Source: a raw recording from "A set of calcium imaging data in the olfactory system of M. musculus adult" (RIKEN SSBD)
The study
In vivo two-photon GCaMP imaging of the adult mouse olfactory system (sensory neuron cell bodies, their axon terminals in glomeruli, and mitral/tufted cells), comparing activity during nasal airflow and during odors at several dilutions.

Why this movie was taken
It is one of many recordings, probably a repeat trial of one field (from the file name). A tracheotomized living mouse gets ethyl hexanoate 1:100 (inferred from the label) for 12 s, with artificial sniffing, one cycle per 0.6 s (inferred). Mitral/tufted cells, probably their dendrites in glomeruli, express GCaMP3 (brighter when calcium rises). Both panels show the same 366 x 24 µm strip, 0.66 µm per pixel. Top: fluorescence (gray). Bottom: dF/F against the mean of 48-53 s, blurred 4 µm: black no change, red to yellow to white increase, blue to cyan decrease. Frames are 0.101 s apart, each the mean of 3 scans, covering 48.0-75.8 s of an 81 s recording. Stimulus times are not recorded; onset near 55 s is inferred from signal timing in sampled trials of the series, so the end would be near 67 s. Motion and bleaching are not corrected; detector offset is not subtracted.

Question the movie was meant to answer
Does calcium along this strip change around the odor exposure, and if so where, when and in which direction?

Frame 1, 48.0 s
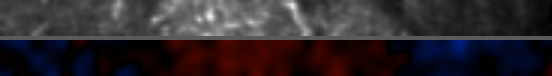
Mitral and tufted cells, the output neurons of the olfactory bulb, are being filmed in a living mouse, probably where their apical dendrites branch inside glomeruli. In each glomerulus, axons of sensory neurons expressing one odorant receptor release glutamate onto these tufts, while periglomerular and short-axon cells shape or suppress the response. Depolarization admits calcium, which brightens GCaMP3; the indicator lags spiking and blurs fast firing. Because the mouse is tracheotomized, artificial sniffs set when air reaches the nose, and ethyl hexanoate will test which glomeruli add an odor response to any airflow-driven activity.

The cells are still in their pre-odor state. The resting fluorescence shows a dense, bright tangle of fine processes in the middle of the strip, which could be glomerular neuropil, with a thicker process beside it that is probably a dendrite. The far end is dimmer, perhaps from sparser labelling, depth or an overlying vessel. Calcium in the central neuropil sits slightly above its own pre-odor average, while the flanks sit near or slightly below theirs. That weak pattern may be one phase of sniff-coupled or spontaneous activity, but slow drift, tissue motion or noise could also produce it, and one frame cannot separate them.

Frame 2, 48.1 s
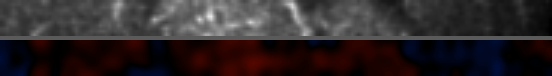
The mitral and tufted cells remain in their resting, pre-odor state, with no calcium event distinguishable from frame-to-frame fluctuation. The central neuropil still sits slightly above its pre-odor average. That persistence makes purely independent frame noise a less likely explanation there, but 0.1 s is only about a sixth of a sniff cycle, and GCaMP3 typically takes hundreds of milliseconds to decay. A sniff-linked rise, spontaneous firing and slow drift would therefore all still look like this.

The flanks are less stable: parts of the neuropil on one side move from slightly below to slightly above baseline, while the dip in the dim far region weakens. Such quick, patchy reversals average only 2-3%. They could be photon noise, especially where sparse signal makes small fluctuations large in dF/F, or a weak sniff ripple with a phase of its own, so they are not good evidence of inhibition being released. The dendrite-like process and the central tangle keep their positions, so no obvious tissue shift accounts for the change.

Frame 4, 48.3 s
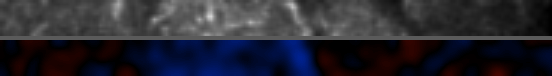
The central mitral and tufted cell neuropil loses its slight elevation and falls a little below its pre-odor average within 0.2 s, first patchily, then as one coherent domain including the dendrite-like process. The neuropil beyond that process stays near or slightly above baseline. A dip shared across roughly 120 µm is hard to explain by independent photon noise, and its speed argues against slow drift as the main cause, which earlier notes left open.

The domain is wider than most mouse glomeruli, whose median effective diameter is about 78 µm [PMC12686850], so it may be one unusually large glomerulus or two neighbours. Its tufts could be sharing a falling sniff phase: less receptor-neuron glutamate, less firing, and calcium cleared from the dendrites. The baseline averages all sniff phases, so a trough below it need not mean inhibition. A fall of about 12% in 0.2 s is within GCaMP3's reach, since it decays over roughly 0.2 s in beating heart cells [PMC4630588]. However, the dip is strongest along the bright process, as a small focus change from heartbeat or breathing could produce. Recurrence at about 0.6 s would favor sniff coupling, though motion locked to the sniff would remain possible.

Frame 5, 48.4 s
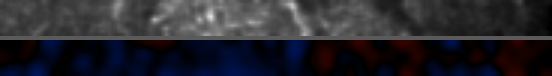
The central mitral and tufted cell dip is already easing. Calcium signal there is still slightly below its pre-odor average, but the deficit is shallower and more broken up. Along the dendrite-like process, where the dip had been deepest, the signal has also partly recovered while the process stays in place. This partial return within 0.1 s fits a trough that turns around, rather than bleaching or steady drift.

If it is neural, the next sniff's receptor-neuron input may be starting to depolarize the tufts again. The fine processes also look slightly crisper, however, so tissue returning toward the focal plane could explain the recovery equally well, and less than one 0.6 s cycle has passed. The neuropil beyond the process stays near or slightly above baseline, so the central dip is still not shared by the whole strip. The opposite flank turns patchily negative by only about 2%, which could be noise or a weak rhythm with a later phase. None of this is an odor response, since the inferred onset is more than 6 s away.

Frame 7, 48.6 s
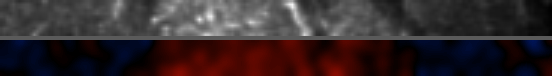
The central mitral and tufted cells probably depolarize together: their tuft signal swings from just below to clearly above the pre-odor average within about 0.1 s, then holds and evens out over the next 0.1 s. The rise covers the diffuse neuropil as well as the bright processes and the dendrite-like process, and structures stay in place. That favors calcium entry over the focus shift raised earlier, without excluding it.

The neuropil beyond the process, which did not share the dip, now joins in and fills in more fully by 48.6 s. The active region spans roughly 170 µm, wide for one mouse glomerulus, so it may include two receiving input almost together. Both outer flanks stay near or slightly below baseline, arguing against a global light change.

Elevation at 48.0 s, a trough near 48.3 s and renewed elevation now fit the 0.6 s sniff, perhaps airflow-driven receptor-neuron input, but one cycle cannot establish rhythm.

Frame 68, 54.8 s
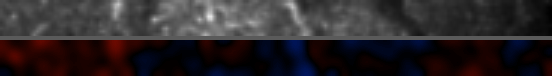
The central mitral and tufted cells are still cycling around their pre-odor average, with no sustained odor response. Their tuft calcium has rippled at every sniff since 48.6 s, with a 0.60 s period and swings of roughly 17%; in the latest cycle it dips near 54.3-54.4 s, peaks around 54.6-54.7 s and is back near baseline by 54.8 s. Ten regular cycles make sniff coupling secure, probably through airflow-driven receptor-neuron input. The ripple is nearly as deep in dim neuropil as in bright processes, and sideways movement of the centre at the sniff rate is under 0.1 µm, so in-plane motion is a poor explanation. A small axial shift is not excluded.

The other areas carry weaker ripples. The neuropil beyond the dendrite-like process usually follows the centre by less than 0.1 s at under half its size, although in this last sniff it is elevated early, at 54.2 s, and near or below baseline at the central peak. The opposite flank ripples by only 2-3% and peaks 0.1-0.15 s after the centre. Its rise at 54.7-54.8 s has that same phase, so it is probably airflow-driven rather than an early odor response. The differing phases fit separate glomeruli.

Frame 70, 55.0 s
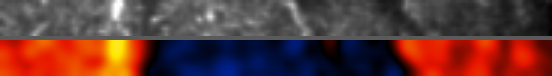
Mitral and tufted cells at the two ends of the strip have begun a strong calcium response, probably the first ethyl hexanoate-laden sniff, while the centre does not join in. The flank on the side opposite the dendrite-like process rises first, by about 20% at 54.9 s and 36% at 55.0 s, most strongly along its bright process. The dim far region is still near baseline at 54.9 s, then jumps by about 20% within one frame. This stagger of about 0.1 s could reflect receptors of different odor sensitivity driving separate glomeruli. The sharp edges near dark gaps in the labelling, and structures that stay put, argue against motion.

The roughly 170 µm between them, including the neuropil beyond the dendrite-like process, dips slightly below baseline. A sniff trough was due about now and the central dip is no deeper than earlier ones, so lateral inhibition is possible but not needed to explain it. The far region's dimness did not mean unresponsive cells. The flank's jump dwarfs the few-percent airflow ripple it showed up to 54.8 s and comes a little later in the sniff, which marks it as a new drive.

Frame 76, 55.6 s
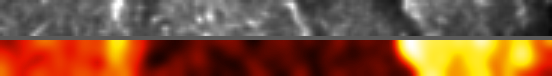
The mitral and tufted cells now show several response dynamics at once, supporting separate glomeruli with different inputs. In the far region, calcium climbs steeply until about 55.2-55.3 s, holds, then steps higher at 55.6 s as the next sniff begins; formerly faint processes there now stand out. The flank at the opposite end instead falls to a trough near 55.4 s and rebounds by 55.6 s, one sniff after its first rise. Because the same indicator can fall that fast, the far plateau is probably not just slow GCaMP3 decay. Prolonged receptor-neuron input or recurrent excitation within the glomerulus could sustain firing there.

The centre peaks at 55.2-55.3 s, one sniff after its last peak, and returns to about 7% above baseline by 55.5 s. The dip at 55.0 s therefore looks more like a sniff trough than lateral inhibition. This peak, about 26% above baseline, is more than twice the largest airflow peak before odor, so airflow alone is unlikely to explain it and odor is probably adding drive to the central tufts too. Neuropil beyond the dendrite-like process rises more weakly, by 12-14% at 55.3-55.5 s, and barely falls afterward, perhaps the start of a slower odor response.

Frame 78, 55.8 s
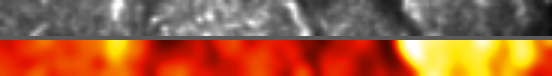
The central mitral and tufted cells are taking up calcium again, on the beat expected for the next sniff: their tuft signal climbs from about 10% above baseline at 55.6 s to about 30% at 55.8 s, roughly 0.6 s after the previous central peak. Diffuse neuropil brightens along with the processes, and structures stay in place, which favors renewed receptor-neuron input over motion. The climb starts from above the pre-odor average rather than below it, and the peak exceeds any airflow peak before odor more than twofold. Odor drive is therefore probably adding to the airflow rhythm, with leftover calcium raising the floor.

The neuropil beyond the dendrite-like process rises at the same time, from about 10% to 24%. It had fallen back little after its first rise, however, so this may be a slower build-up of its own response rather than a sniff ripple shared with the centre.

The opposite flank, which rebounded earlier, peaks around 55.7 s and is already easing while the centre is still climbing, probably reflecting a different sniff phase. The far region barely changes, holding its strong response near 90% through this part of the sniff, consistent with sustained input or slow calcium clearance.

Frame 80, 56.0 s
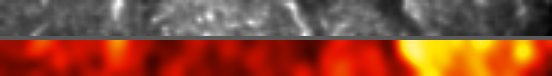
The mitral and tufted cells in three areas enter the falling phase of this sniff, probably as receptor-neuron input wanes and calcium is cleared from their tufts. The opposite flank drops from about 39% to 23% above baseline, about 0.6 s after its last trough, while its bright process keeps more signal. The centre fades from its 30% peak at 55.8 s but is still about 19% up.

The neuropil beyond the dendrite-like process does the opposite: it keeps rising, from about 24% to 30%, and fills in toward its far edge. It started upward with the centre but is building across sniffs instead of cycling back down. That difference argues against a global light change and fits a separate glomerulus with slower or facilitating input.

The far region falls most, from about 89% to 63%, unevenly, with its edge process and a spot near the strip's end staying strongest. Its strong odor response thus appears to carry a sniff ripple, though early adaptation could also contribute.

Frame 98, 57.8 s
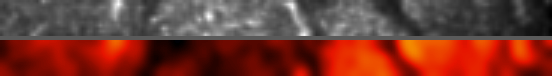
The mitral and tufted cells have moved from odor onset into a redistributed response. Calcium in the far region still ripples with each sniff, but its peaks step down from about 90% above baseline at 55.8 s to 78%, 67% and then 53% at 57.6 s. The neuropil beyond the dendrite-like process meanwhile builds to about 50% by 57.1-57.2 s, then eases to 33-38%. These opposite trends argue against bleaching or a global light change. In other mice, glutamate input onto these dendrites adapts in some glomeruli and facilitates in others, with more adaptation at higher odor concentration [PMC8059884]. Receptor-neuron adaptation could therefore be trimming the far response and slower recruitment building the other, although periglomerular inhibition is not excluded.

That neuropil stays well above baseline throughout the latest sniff, so airflow alone cannot explain it. It is highest at 57.2 s and weakest around 57.5-57.6 s, when the centre and far region peak. The opposite flank surges with little loss, peaking slightly earlier than the centre, at 57.4-57.5 s. Distinct glomerular inputs with different delays fit this sequence.

The centre falls to only about 4% above baseline at 57.3 s, but its airflow troughs before odor lay well below baseline and its peaks still reach 23-26%. Its whole rhythm is lifted, which fits modest odor drive there.

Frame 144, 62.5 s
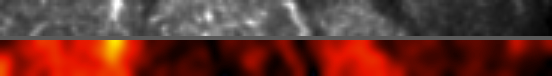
The mitral and tufted cells have moved into a late response pattern in which the far region has largely lost its odor response while two other areas keep theirs. The far region's sniff peaks shrink from about 40% above baseline near 58.1 s to about 13% in the latest sniff, with troughs close to baseline at 62.1-62.2 s. That remaining ripple is larger than any it showed before odor, so its cells still receive some odor-laden input. Odor ending early is unlikely, because the opposite flank still surges by about 40%, peaking at 62.3-62.4 s, and the neuropil beyond the dendrite-like process remains clearly elevated throughout. Receptor-neuron adaptation is a good candidate for the far decline, since prolonged odor habituates glomeruli mainly in the periphery in other mice [PMC4585128]; local inhibition could also contribute.

The centre loses its odor-added drive over the same seconds. Its sniff peaks shrink from about 24% to 8%, and its trough at 62.1-62.2 s reaches about -11%. Those are much the same peaks and troughs as airflow produced before odor, so the trough does not by itself show lateral inhibition. The neighbouring neuropil is highest just then, near 62.2-62.4 s, so it now runs almost opposite in phase to the centre.

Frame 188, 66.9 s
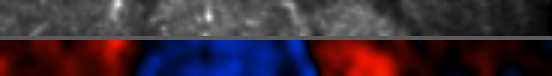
The mitral and tufted cells still show odor-driven activity in two areas late in the inferred exposure, while the centre's sniff rhythm has sunk lower. Central calcium is below its pre-odor average for most of the latest sniff, only about reaching it at 66.5-66.6 s. At the matching sniff phase near 62.5 s the centre was slightly positive. Inhibition recruited by active neighbouring glomeruli could produce this, as could receptor-neuron adaptation, weaker airflow input or slow focus drift; uniform bleaching alone would not spare the flanks. The low band along the dendrite-like process follows one edge, with the other edge relatively raised. About 1 µm of sideways drift would do that, so it is weak evidence about calcium in the process itself.

The opposite flank has surged by about 36-40% at every sniff, most recently near 66.5 s. By 66.9 s it is only about 8% above baseline, lower than any trough since the response began and still falling when the next surge should be starting, so odor may have stopped arriving. The neuropil beyond the process remains elevated throughout, highest when the centre and flank are low, but it has eased from roughly 35% to about 20%. The far region gives only a weak rise at 66.5-66.6 s, consistent with its odor response having largely adapted or been suppressed.

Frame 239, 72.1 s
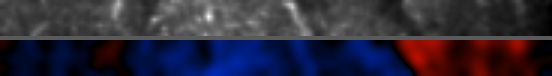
The mitral and tufted cells pass through two after-odor states. The opposite flank makes no surge after 66.5 s and is back at baseline by 67.0-67.1 s, so its odor drive has gone, consistent with the inferred end. The neuropil beyond the dendrite-like process instead rises again, from about 15% above baseline at 66.8 s to 37% at 67.2-67.3 s. It stays raised for about 2.5 s, then sinks to about 12% below baseline. The far region dips by 6-8% near 67.7 s, then climbs as that neuropil falls, crossing baseline near 69.7 s and reaching about 10% by 72.1 s, most strongly along its edge process.

Three repeat trials of this field show the same handover, so chance focus drift is unlikely. Glutamate input to some glomeruli also outlasts the odor in other mice [PMC8059884], which could hold up the neuropil; release from inhibition could add the jump. The far rise lacks the sniff surges of its odor response, so fresh odor with each sniff is a poor explanation. Release from inhibition, or receptor neurons recovering from adaptation or depolarization block, would fit better.

The centre keeps its sniff ripple, only slightly reduced, but its mean drops from about -6% to -14%, mostly after 69 s. The flank is quiet by then and the neuropil is failing, so inhibition by active neighbours becomes less convincing. Uniform bleaching would also have lowered the flank. Reduced receptor-neuron drive is possible.

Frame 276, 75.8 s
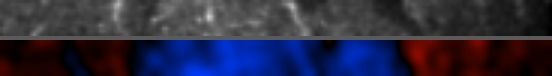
The mitral and tufted cells are settling into airflow-driven activity, without odor-sized surges. The central tufts still swing by about 14% with each sniff: calcium is lowest near 75.3 s, almost reaches the pre-odor average at 75.5 s and is low again by 75.8 s. Receptor-neuron input probably still paces them, from a lowered mean that has recovered only slightly. A narrow rise along one edge of the dendrite-like process at 75.5 s, with the other edge lower, fits the slight sideways drift seen earlier more than calcium within the process.

The opposite flank rises weakly at 75.6 s and stays up as the centre falls, the same lag behind the centre as before odor, so its airflow rhythm has returned.

The neuropil beyond the process stays 10-15% below baseline even at the central peak and has almost lost the weak sniff ripple it had before odor, fitting a separate glomerulus whose airflow input or excitability is reduced. The far region's after-odor activity peaks at about 13% near 73.4-73.8 s, then eases to 6-7%, without sniff surges, perhaps as rebound fades or receptor neurons finish recovering. Uniform bleaching cannot explain these differences, but local focus drift could contribute.

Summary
Mitral and tufted cells receive glutamate from sensory neurons in glomeruli, where local interneurons shape their firing; GCaMP3 reports the resulting calcium. Before odor, the central tufts swing by about 17% at every 0.60 s sniff, consistent with airflow drive, and neighbouring areas ripple more weakly at other phases. In-plane motion is too small to explain this, though axial motion may contribute. From about 54.9 s, cells at both ends respond strongly. The flank opposite the dendrite-like process makes 20 surges of similar strength, one per sniff, the last near 66.5 s. The far region peaks near 90% at 55.7-55.8 s, then declines over about 5 s to a residual sniff ripple. Neuropil beyond the process builds to about 50% by 57.1 s and eases to about 20%. The centre is lifted too: its sniff peaks reach 25-30%, then return to pre-odor size by about 62 s and sink below it. After odor, the neuropil rises again and outlasts the flank by about 2.5 s while the far region dips below baseline. Near 70 s they exchange: the neuropil falls below baseline and the far region rises by about 10%, fading slightly by 75.8 s.

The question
Yes: calcium changes around the exposure, differently by place. The opposite flank rises from 54.9 s and returns to baseline by 67.1 s. The far region rises strongly from 55.0 s, is mostly back by 61-62 s, dips near 67.7 s and is raised again from about 70 s. Neuropil beyond the process is elevated from about 55.3 to 69.5 s, then about 12% below baseline. The centre gains a transient increase from 55.2 to about 61 s, then sinks to about 14% below baseline near 71 s.

Three repeat trials of the same field show the same pattern in all four areas, so chance drift is unlikely, and the flank's return to baseline excludes uniform bleaching. The cause of the decreases remains open. Odor causation is still inferred: stimulus times are unrecorded and no air-only trial was available.

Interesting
1. The far region fades during exposure, undershoots at its end and then rises without sniff surges, while the flank surges throughout. Its receptor neurons may adapt or enter depolarization block, or inhibition may silence its tufts. Other work favors peripheral adaptation [PMC4585128] and finds that calcium in these dendrites closely follows their glutamate input [PMC8059884]. I am confident of the pattern, unsure of the cause. Imaging receptor-neuron terminals alongside the tufts across dilutions, then blocking GABA receptors, would separate these.

2. Neuropil beyond the dendrite-like process follows the centre by less than 0.1 s before odor but runs nearly opposite to it during odor, and rises again at odor end. It may receive delayed, tonic excitation that each odor sniff interrupts with inhibition from its neighbours. Confidence in the phase change is good, because the repeats share it, and in the mechanism low. Recorded airflow at varied sniff rates, with GABA block, would test it.

3. The centre's mean sinks after its odor-added drive ends and falls further near 69-70 s, although its neighbours have quietened or are quietening. It starts each repeat at a similar resting brightness, so permanent bleaching is unlikely. Reduced receptor-neuron drive, lasting inhibition or recurrent focus drift remain; confidence in a neural cause is moderate to low. Air-only trials and a calcium-insensitive reference fluorophore would test this.

